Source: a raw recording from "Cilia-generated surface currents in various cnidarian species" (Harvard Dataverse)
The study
The authors filmed live cnidarians from many groups (corals, anemones, corallimorpharians, zoanthids, octocorals, hydrozoans, scyphozoans, cubozoans and a staurozoan) after applying fluorescent beads, to trace any water movement along the body surface. There are usually three specimens or colonies per species, with no recorded treatments or controls.

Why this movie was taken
It is one recording of that survey, specimen #1 of the scyphozoan Stomolophus meleagris, probably the small polyp stage (inferred, not recorded). A concentrated suspension of 63-75 µm beads was applied at an unrecorded time. It is a single-view magnified colour video under red fluorescence lighting. Beads are bright dots, clumps or clouds, and discs when out of focus; cilia are not labelled and no tissue stain is recorded. Orientation is unknown; the round black border is the edge of the optics. Frames are 0.0667 s apart, from 0.0 to 13.9 s of a 14 s video, assuming its frame rate is real time; one frame in two is kept. Scale is roughly 8.4 µm/pixel (inferred). Beads can also move by sinking, leftover flow or animal movement, and can stick in mucus; view, focus or brightness changes can come from the camera or operator.

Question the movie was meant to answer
Do beads move along the animal's surface, and if so where, in which direction and how fast?

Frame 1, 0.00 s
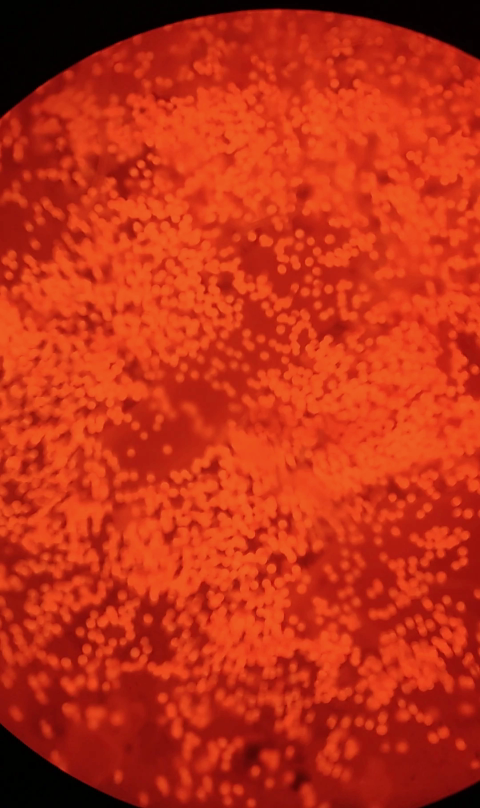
The animal is *Stomolophus meleagris*, the cannonball jellyfish, probably as its small attached polyp. A scyphozoan polyp is a two-layered sac with mesoglea between the layers and a mouth ringed by tentacles that carry stinging cells. In scyphozoans generally, many epithelial cells bear cilia and gland cells secrete mucus. Coordinated beating can drive water along the surface, clearing debris, renewing the boundary layer or carrying food toward the mouth, while tentacles and muscles capture and transfer prey. Whether this species' outer surface makes such a current is the question here.

The beads act as tracers, but at 63-75 µm they are far larger than a cilium and sink, so only steady transport along tissue, distinct from settling or body movement, would point to ciliary pumping.

At the start, a heavy bead load lies in dense drifts with sparser gaps, at several focal depths, and hides any clear body outline, mouth or tentacles. Many beads are round, but those at one side and in part of the sparser region are drawn out in shared local directions. They may have been moving during the exposure, though one frame cannot separate ciliary flow from leftover stirring, sinking, animal contraction or optical blur. Surface transport is therefore still untested.

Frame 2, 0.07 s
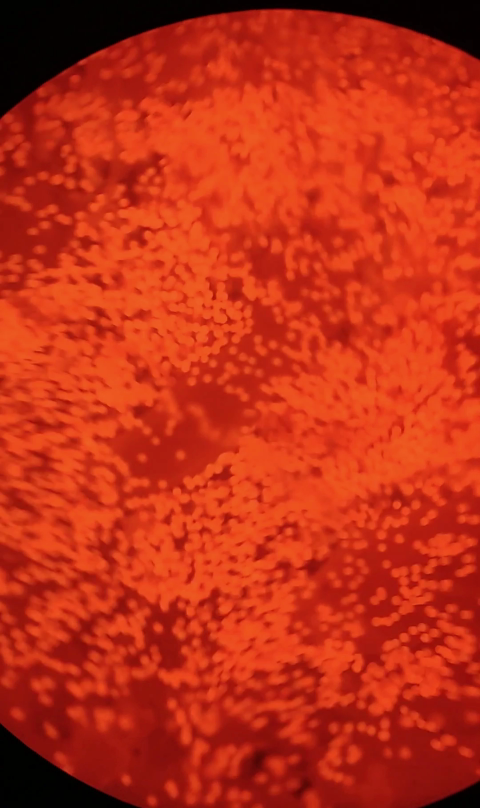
The whole preparation lurches across the view, and the bead-laden water probably moves within it as well. Floor features and the beads resting beside them shift by roughly 0.09 mm in 0.07 s, and most bead drifts shift by nearly the same amount in the same direction. A knock to the dish or camera therefore explains the apparent 1-2 mm/s jump of clumps; neither muscle nor cilia need be involved. Once that shift is allowed for, most drifts have moved by no more than about 0.05 mm.

The jolt does not explain everything. Beads that were round across much of the lower field are now drawn into streaks. These slope one way at one flank and bend to another slope beyond the denser central drift, while beads in the sparse central gap stay rounder. A rigid shake would smear all beads alike, so some local water motion, probably left over from adding the beads, is likely; ciliary beating could contribute. The drifts largely keep their shape, as expected over so short a time whether or not mucus binds them. With no body surface or mouth visible, transport along the epithelium remains unproven.

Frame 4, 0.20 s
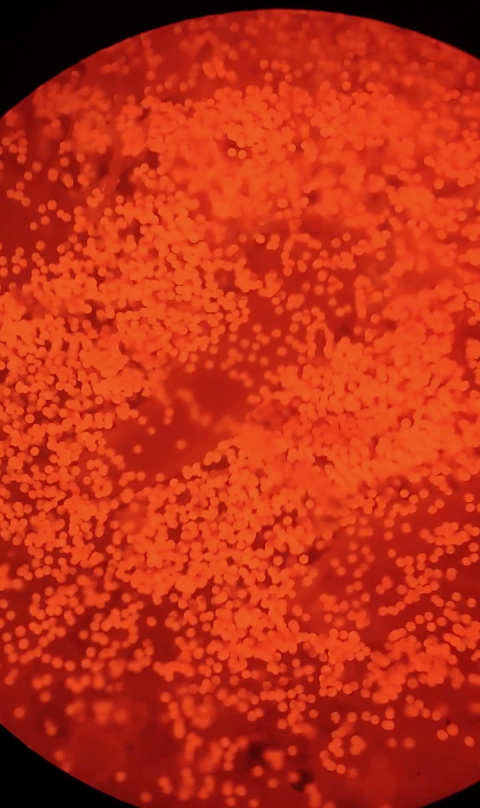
Bead-laden water streams past some places and not others, which points to leftover stirring rather than to a cilia-driven stream along tissue. The preparation also swings back across the view by 0.06-0.08 mm, and this carries the bead chains beside the sparse region and the beads in the central gap together. Their shared shift of about 0.1 mm is therefore mostly the view moving.

With that motion allowed for, the drift on the far side of the central gap still moves by roughly 0.1 mm in 0.13 s, approaching 1 mm/s, while beads on the opposite flank move by only about 0.02 mm. So local a difference cannot come from the camera. The streaked beads also turn round within about 0.07 s although the view keeps jolting as strongly, so the streaks probably recorded brief, fast water motion, though an optical contribution cannot be ruled out.

No mucus, mouth or tentacle can be identified confidently, and any steady ciliary pumping is hidden beneath this motion.

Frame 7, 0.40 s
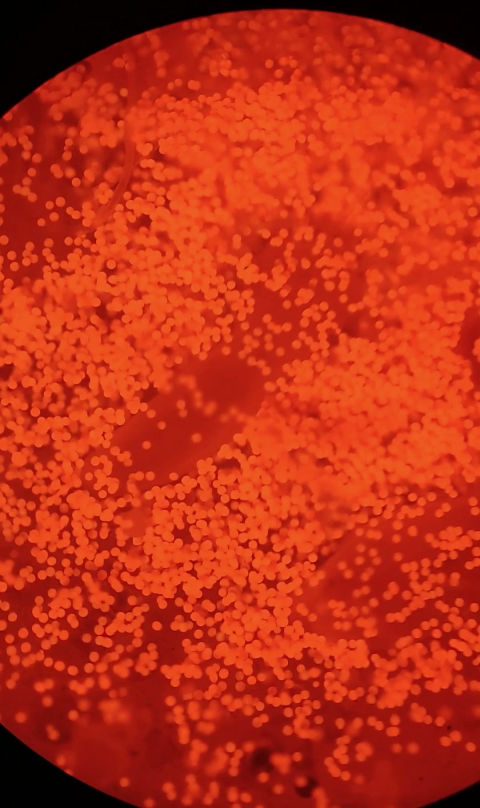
Leftover water motion carries beads over most of the field, fastest over the central gap. The view itself moves by about 0.06 mm, which adds to the apparent travel of some beads and cancels that of others: a ring-shaped cluster on one flank seems to stay put but has really moved over the floor. Relative to the floor, beads over the central gap travel about 0.1 mm, or 0.5 mm/s, toward its far end. The neighbouring drifts move at about 0.35-0.5 mm/s, while beads on the lower flank manage only about 0.1 mm/s.

Because the drifts share most of this motion, bulk flow from adding the beads is the simplest driver. Nothing visible shows muscle stretching tissue under the beads. Ciliary pumping could be adding to the stream over the gap, but it cannot be separated from the bulk flow yet. Near one margin a curved, translucent strand becomes clearer, possibly a tentacle or mucus thread, but too faint to identify.

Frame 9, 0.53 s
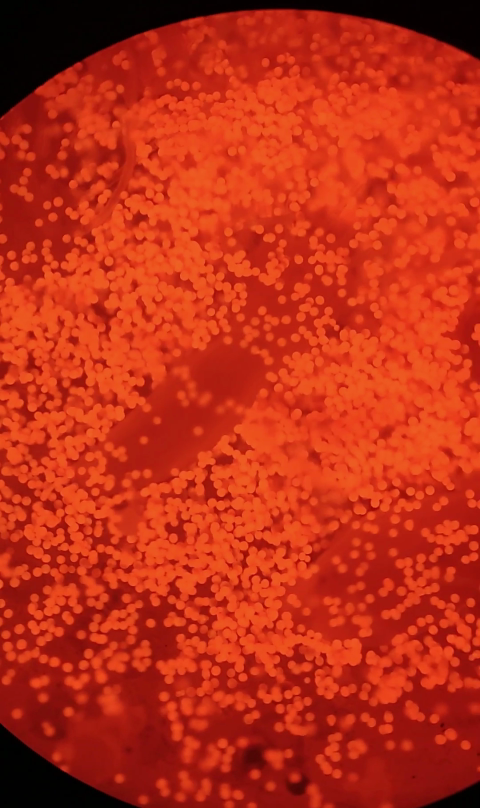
The view and preparation jolt again, by about 0.07 mm, and this accounts for most of the motion shared by the lower clump, the isolated bead and the small dark specks on the floor. Beneath the jolt, water still carries beads. Relative to the floor, beads on the central gap advance by about 0.04-0.06 mm toward its far end, roughly 0.3-0.45 mm/s, and the drift beside it moves about as fast. Beads on the lower flank go more slowly, at about 0.2 mm/s. This is slower than just before for most of the field, as expected of stirring that is dying away, though the intervals are short. The curved strand hardly shifts.

The central gap and the sparse area on the lower flank now look like smooth, translucent surfaces with definite borders. They may be exposed animal tissue that holds few beads, but no mouth or tentacle confirms this. Beads are moving over both surfaces, yet the surrounding drift moves too, so ciliary transport remains undemonstrated.

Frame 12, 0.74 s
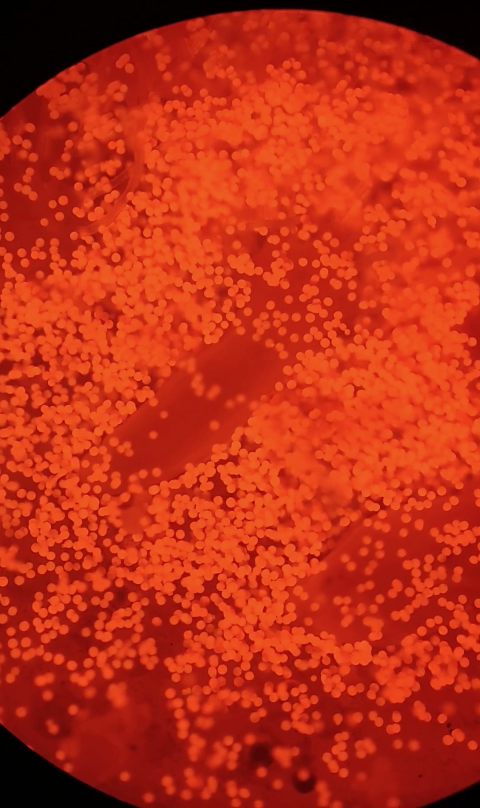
Beads are moving over the smooth central surface rather than riding on it. The view shifts by about 0.06 mm, which accounts for the small common motion of the isolated lower bead, the dark floor specks and the near end of the central surface. Beyond that shift, beads on the central surface advance lengthwise by about 0.05-0.09 mm, or roughly 0.2-0.4 mm/s, and its bare part grows because the bead front at the far end retreats. This looks like clearing, not like tissue lengthening.

The drift beside it moves at a similar speed, so a bulk current left from stirring could still be the driver. On the lower surface beads creep the same general way at about 0.15 mm/s, while floor beads stay within about 0.01 mm of their places.

The curved strand now resolves into fine lines and one border of the lower sparse area sharpens. These may be mucus threads, tentacles or body folds, but no mouth confirms which. Ciliary transport remains possible but undemonstrated.

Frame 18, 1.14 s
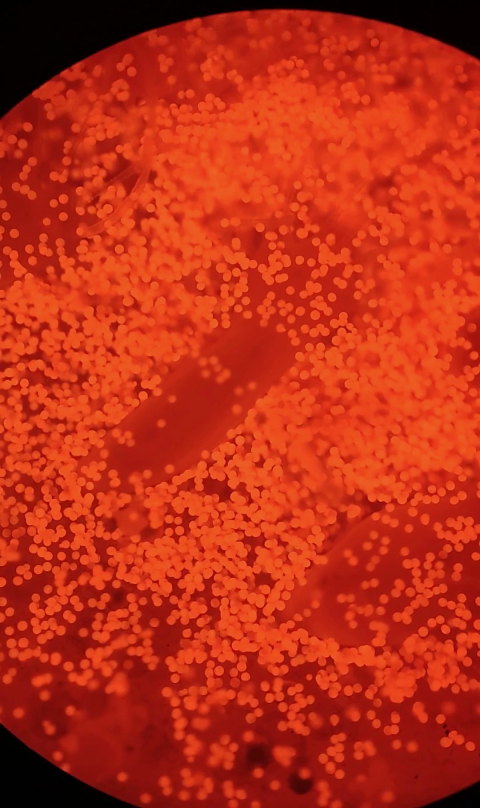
Both smooth surfaces are now moving beads while the floor keeps still. On the central surface, beads advance lengthwise by about 0.15-0.25 mm, or 0.4-0.6 mm/s. Its side borders hold their place, so the lengthening bare area is being uncovered by departing beads rather than stretched by muscle, and the dark gap opening in the drift below fits the same clearing.

On the lower surface, the bead group drifts away from the rounded tip by about 0.06 mm, around 0.15 mm/s. That is easy to miss beside the faster central stream, but floor beads move by only about 0.01 mm over the same time. The drift there also draws back from the rounded edge, uncovering a wider translucent margin.

The drifts alongside still travel at about 0.2-0.3 mm/s. Leftover stirring therefore remains a real contributor, although the beads on the central surface already go faster than the water and drift around them. A surface drive such as ciliary beating would produce that pattern, as would a current squeezed over raised tissue.

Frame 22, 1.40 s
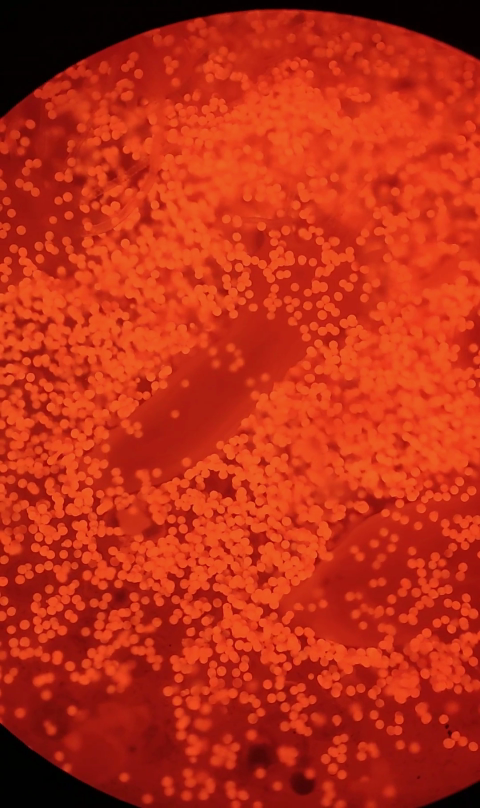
Beads slide over the central surface faster than anything around them. Along mid-surface they travel about 0.13-0.18 mm, or 0.45-0.65 mm/s, while beads near the trailing end move less and the surface's side borders stay where they were. Stretching tissue could not carry mid-surface beads past fixed borders, so slip over the surface is the better reading.

The drifts on either side move the same general way at about 0.2-0.3 mm/s, less than half as fast. The lower surface also carries its beads, by only about 0.03 mm or 0.1 mm/s, against about 0.005 mm for beads on the floor. A fading bulk current probably still pushes the drifts. The extra speed on the central surface suggests a drive at the tissue, most simply cilia, though flow speeding up over a raised body or a pulled mucus sheet could do the same.

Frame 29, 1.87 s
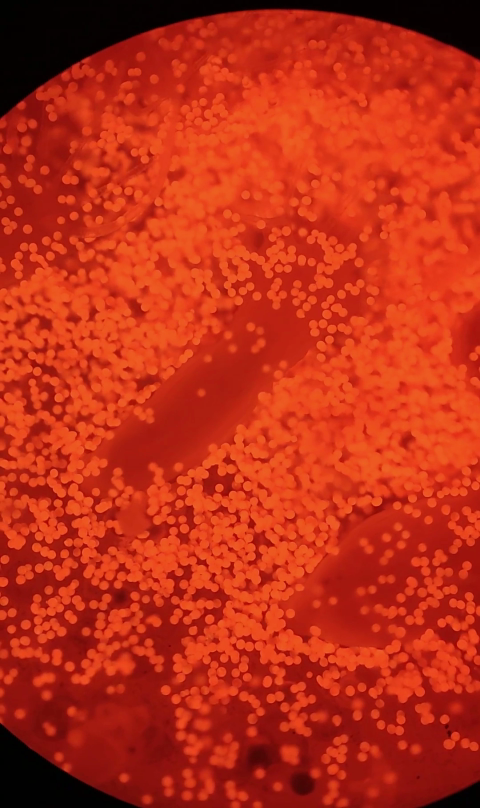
The central smooth surface now shows the best candidate so far for transport along tissue. Its isolated bead travels lengthwise by about 0.28 mm at a nearly even 0.6 mm/s, and the small bead group ahead moves the same way at a similar or slightly lower speed. Its side borders stay fixed, and beads along its trailing lower rim barely move, so slip over the surface is well supported.

Meanwhile the drifts on either side have slowed to about 0.15-0.2 mm/s. A bead that holds its pace while its surroundings slow is hard to explain by dying stir-up flow. A sustained drive at the tissue, such as cilia, fits better; a pulled mucus sheet is also possible. Surface currents driven by epidermal cilia are known in other cnidarians, for example running toward the mouth in black corals (PMC13319206).

The lower surface carries beads too, by about 0.05 mm or 0.1 mm/s, with a close pair near its tip moving at about 0.1-0.2 mm/s. Floor beads and dark specks stay fixed, which rules out a shift of the view.

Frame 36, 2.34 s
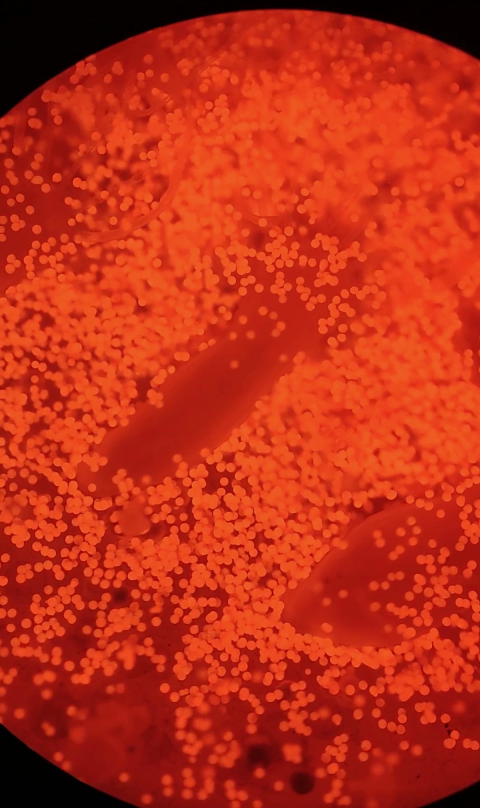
The central smooth surface is still moving beads along its length, and local ciliary pumping now looks more likely than leftover stirring. Its isolated bead travels about 0.36 mm at 0.75-0.8 mm/s, faster than before, so the drive has not faded and may vary along the surface. Beads sliding along the upper rim and the small group ahead go the same way by about 0.25 mm, so the isolated bead gains on them. The far cluster shifts only about 0.1 mm. This slowing could reflect crowding, mucus holding beads, or water turning away from the tissue.

The drift along the upper side has slowed to about 0.1 mm/s and a notch within it stays nearly in place, although the drift between the two surfaces still moves at about 0.2 mm/s. Flow channelled between bead piles or pulled mucus could still contribute. On the lower surface, nearly all beads keep moving away from the tip at about 0.12 mm/s while floor specks stay fixed, so the second surface shows the same kind of transport, more slowly.

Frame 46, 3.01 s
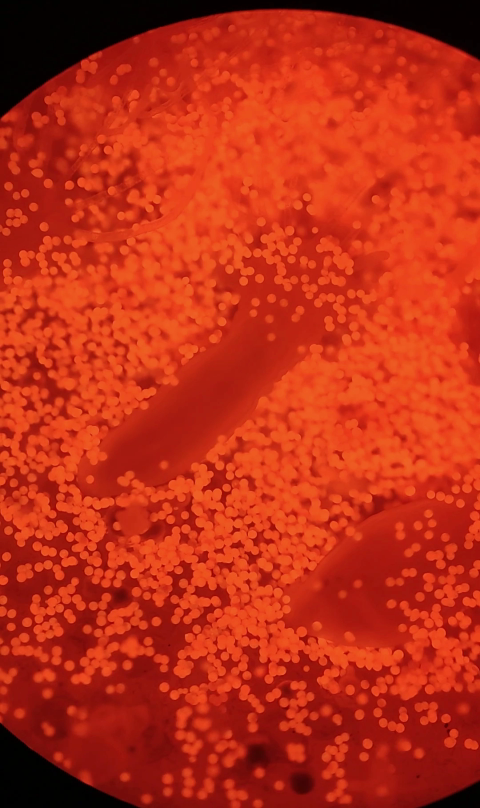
The central smooth surface keeps carrying beads along its length, but its leading bead now seems to meet slower water or crowded beads. The isolated bead travels about 0.38 mm, at nearly 0.7 mm/s in the first half and below 0.5 mm/s in the second, as it closes on the small group ahead. That group advances only 0.1-0.2 mm, and rim beads move about 0.2 mm, partly outward. Behind them the surface is left almost bare, with clearer borders on both sides.

Dark specks and a rounded body by the trailing end stay put, so the view is not moving. The curved strand does move: its bend sweeps about 0.2 mm toward the central surface while its thick end stays by the third smooth area. It behaves like a flexible filament anchored at one end, probably a tentacle, either bending by muscle or carried by water.

The neighbouring drifts have slowed to about 0.1 mm/s, while the bead pair on the lower surface holds about 0.2 mm/s. Surface motion outlasting the drift's motion is what sustained ciliary pumping would give, although a pulled mucus layer also fits.

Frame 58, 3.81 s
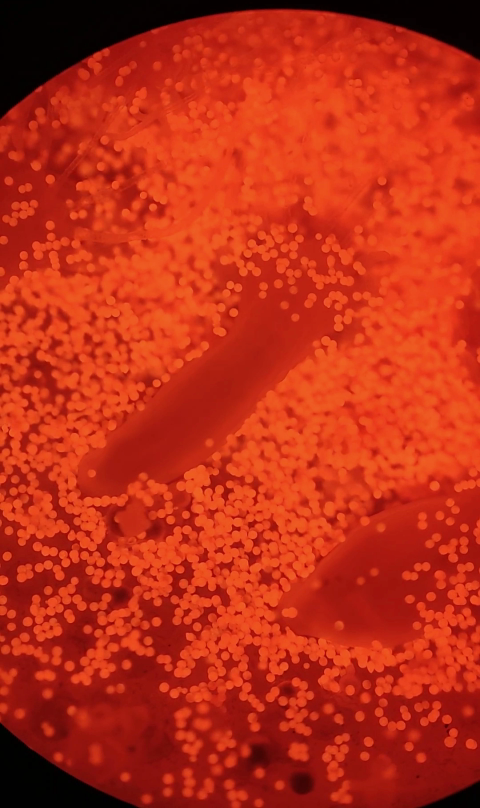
Both smooth surfaces go on carrying beads while the drift around them nearly stops, so local surface transport, probably ciliary, gains its strongest support so far. On the lower surface, a close pair and a bead nearer the lower rim each travel about 0.17-0.19 mm at a steady 0.2 mm/s or slightly more. Beads along the upper rim and farther in drift similarly, leaving the rounded tip barer. The drifts beside the two surfaces have fallen to about 0.05-0.07 mm/s, and floor specks stay fixed, which argues against both a view shift and lasting stir-up flow.

On the central surface, one bead follows the lower rim at about 0.5 mm/s, while the bead closing on the far group slows to about 0.3 mm/s, so the brake looks local, probably crowding, mucus or water turning off the tissue. Both surfaces move beads away from their exposed tips in much the same direction. That suits similarly oriented ciliated bodies, the lower one pumping more weakly, but a weak shared current over raised tissue or a pulled mucus layer remains possible.

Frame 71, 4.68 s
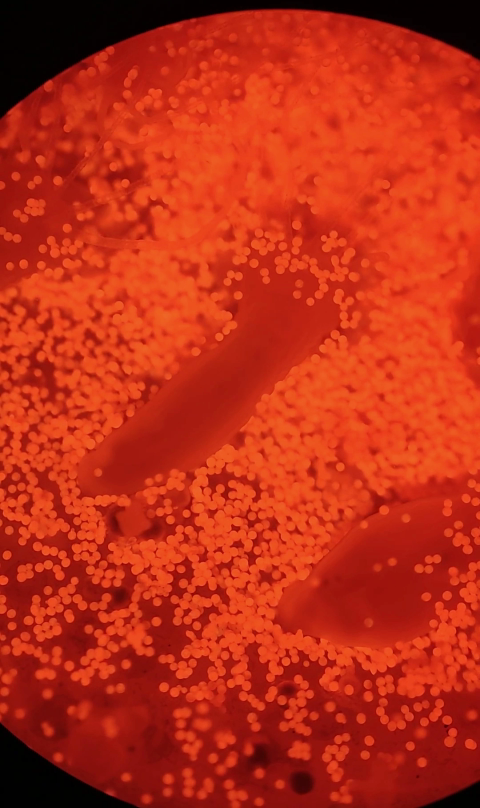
Both smooth surfaces keep clearing their beads, and sustained local drive, probably ciliary, remains the best explanation. On the lower surface the close pair advances about 0.18 mm at 0.2 mm/s and the bead near the lower rim about 0.25 mm at nearly 0.3 mm/s. That is no slower than before, whereas the drifts alongside have faded to about 0.03-0.04 mm/s, as leftover stirring should. The pair keeps its spacing, so a soft mucus layer carrying both beads cannot be excluded.

The central surface is now nearly bare along its length, and its beads sit in an arc around the far end and along both rims. Transport there apparently ends in a crowded zone, where water turning off the tissue or mucus could hold beads. A bead near the exposed tip creeps only about 0.05 mm, so drive may be weak there, or that bead may be stuck.

Beads and specks on the nearby floor stay fixed. Loose beads on the third smooth area beside the filaments also drift about 0.1 mm and gather, so that surface may be moving beads too, or some slow bulk flow may persist there.

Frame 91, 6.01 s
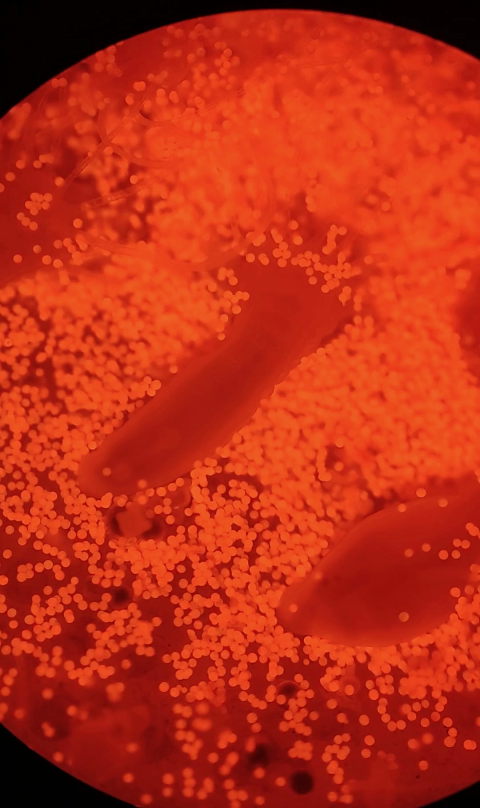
The cleared surfaces now read more like polyp bodies, with beads carried from the narrow end toward the wide one, although the lower body runs out of the field before its far end. On the central body, beads still lying near the flared end retreat by roughly 0.15-0.25 mm, baring a broad shoulder and leaving a fringe beyond it. The neighbouring strands resolve into long curved filaments, and the bend of the thickest sweeps about 0.2 mm toward that body while its thick end stays fixed at the edge of the third body. It is probably a tentacle of that neighbour, bending or trailing in the water, rather than part of the central body. If the central body's flared end is oral, as its shape suggests, transport runs from base toward mouth. The mouth itself is not visible.

On the lower body, the bead pair and the rim bead advance another 0.3 mm at about 0.23 mm/s. The pair keeps or slightly raises its pace and spreads a little, while the rim bead slows. There is thus no general decay, and a bead has appeared on the bare tip, probably drawn in from the rim. Sustained ciliary drive still fits best. The central tip bead only creeps, so drive near the base seems weak.

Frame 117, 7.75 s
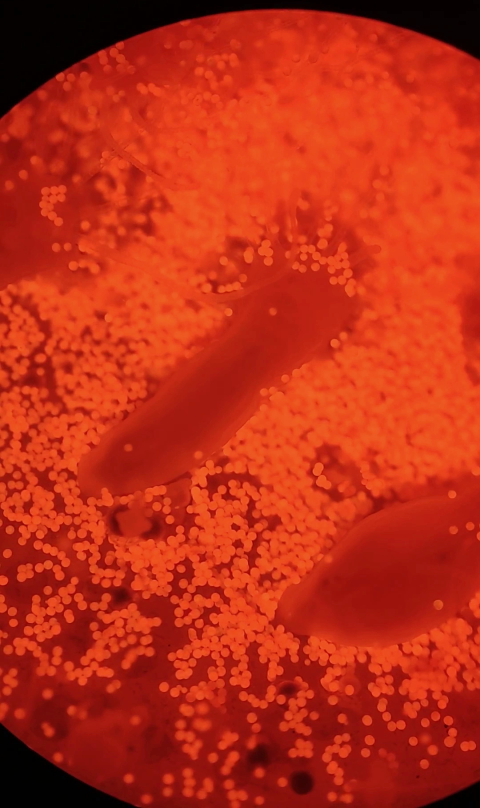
The central polyp still moves beads from its narrow end toward its wide end, and short, fine filaments now fan out from the rim of that wide end like tentacles, so transport probably runs from base toward mouth. The thick filament sweeps another 0.3 mm or so until it lies across the flared shoulder. Its thick end stays anchored at the edge of the third body, so it is more likely that neighbour's tentacle reaching across than one of the central polyp's own. Several beads line up along it, either held there or merely overlying it, so capture is not shown.

An apparent single bead on the upper rim travels about 0.7 mm, slowing from roughly 0.5 to 0.3 mm/s near the flare, where the ciliary current may turn away or meet crowded beads and tentacles. The bead near the basal tip now advances about 0.3 mm and is picking up speed, so it may have been briefly stuck, or may be leaving a region of weak drive.

On the lower body, beads move about 0.2-0.25 mm/s, much as before, while floor specks and the neighbouring drift stay nearly fixed. Sustained ciliary pumping is favoured, although cilia remain unseen.

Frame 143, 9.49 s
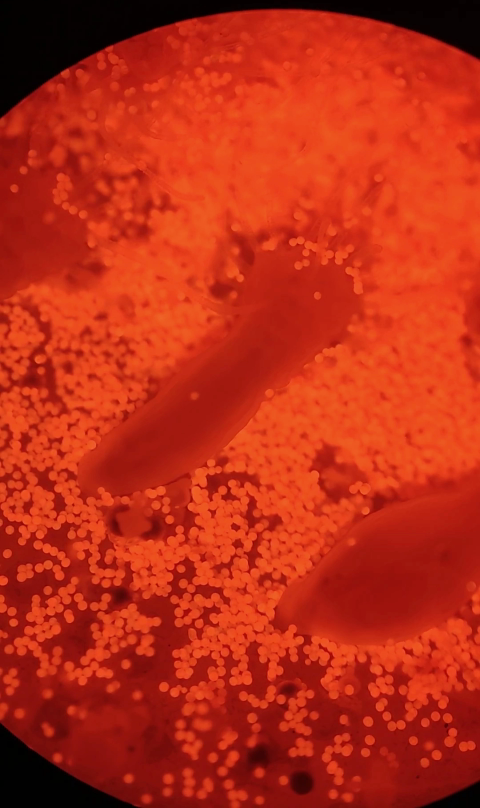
The central polyp is still pumping water from base toward mouth end, and its drive seems strongest along mid-body. The bead that left the basal tip travels about 0.7 mm up the column, speeding up from roughly 0.3 to 0.6 mm/s or slightly more, while floor specks and the body outline stay put. Acceleration this late is hard to explain by fading stir-up flow and favours cilia. It also supports weaker drive near the base, although the bead may simply have lifted clear of slow water next to the tissue. Another bead near the flare slows from about 0.3 to 0.2 mm/s, so surface flow probably spreads or turns outward there.

The flare now shows a broad, blunt end with fine filaments, strengthening its reading as the oral end. The row of beads by the thick tentacle breaks up, so most were not firmly held. On a third smooth surface, a bead cluster stretches into a chain, suggesting shear there; the lower body transports beads at about 0.2 mm/s.

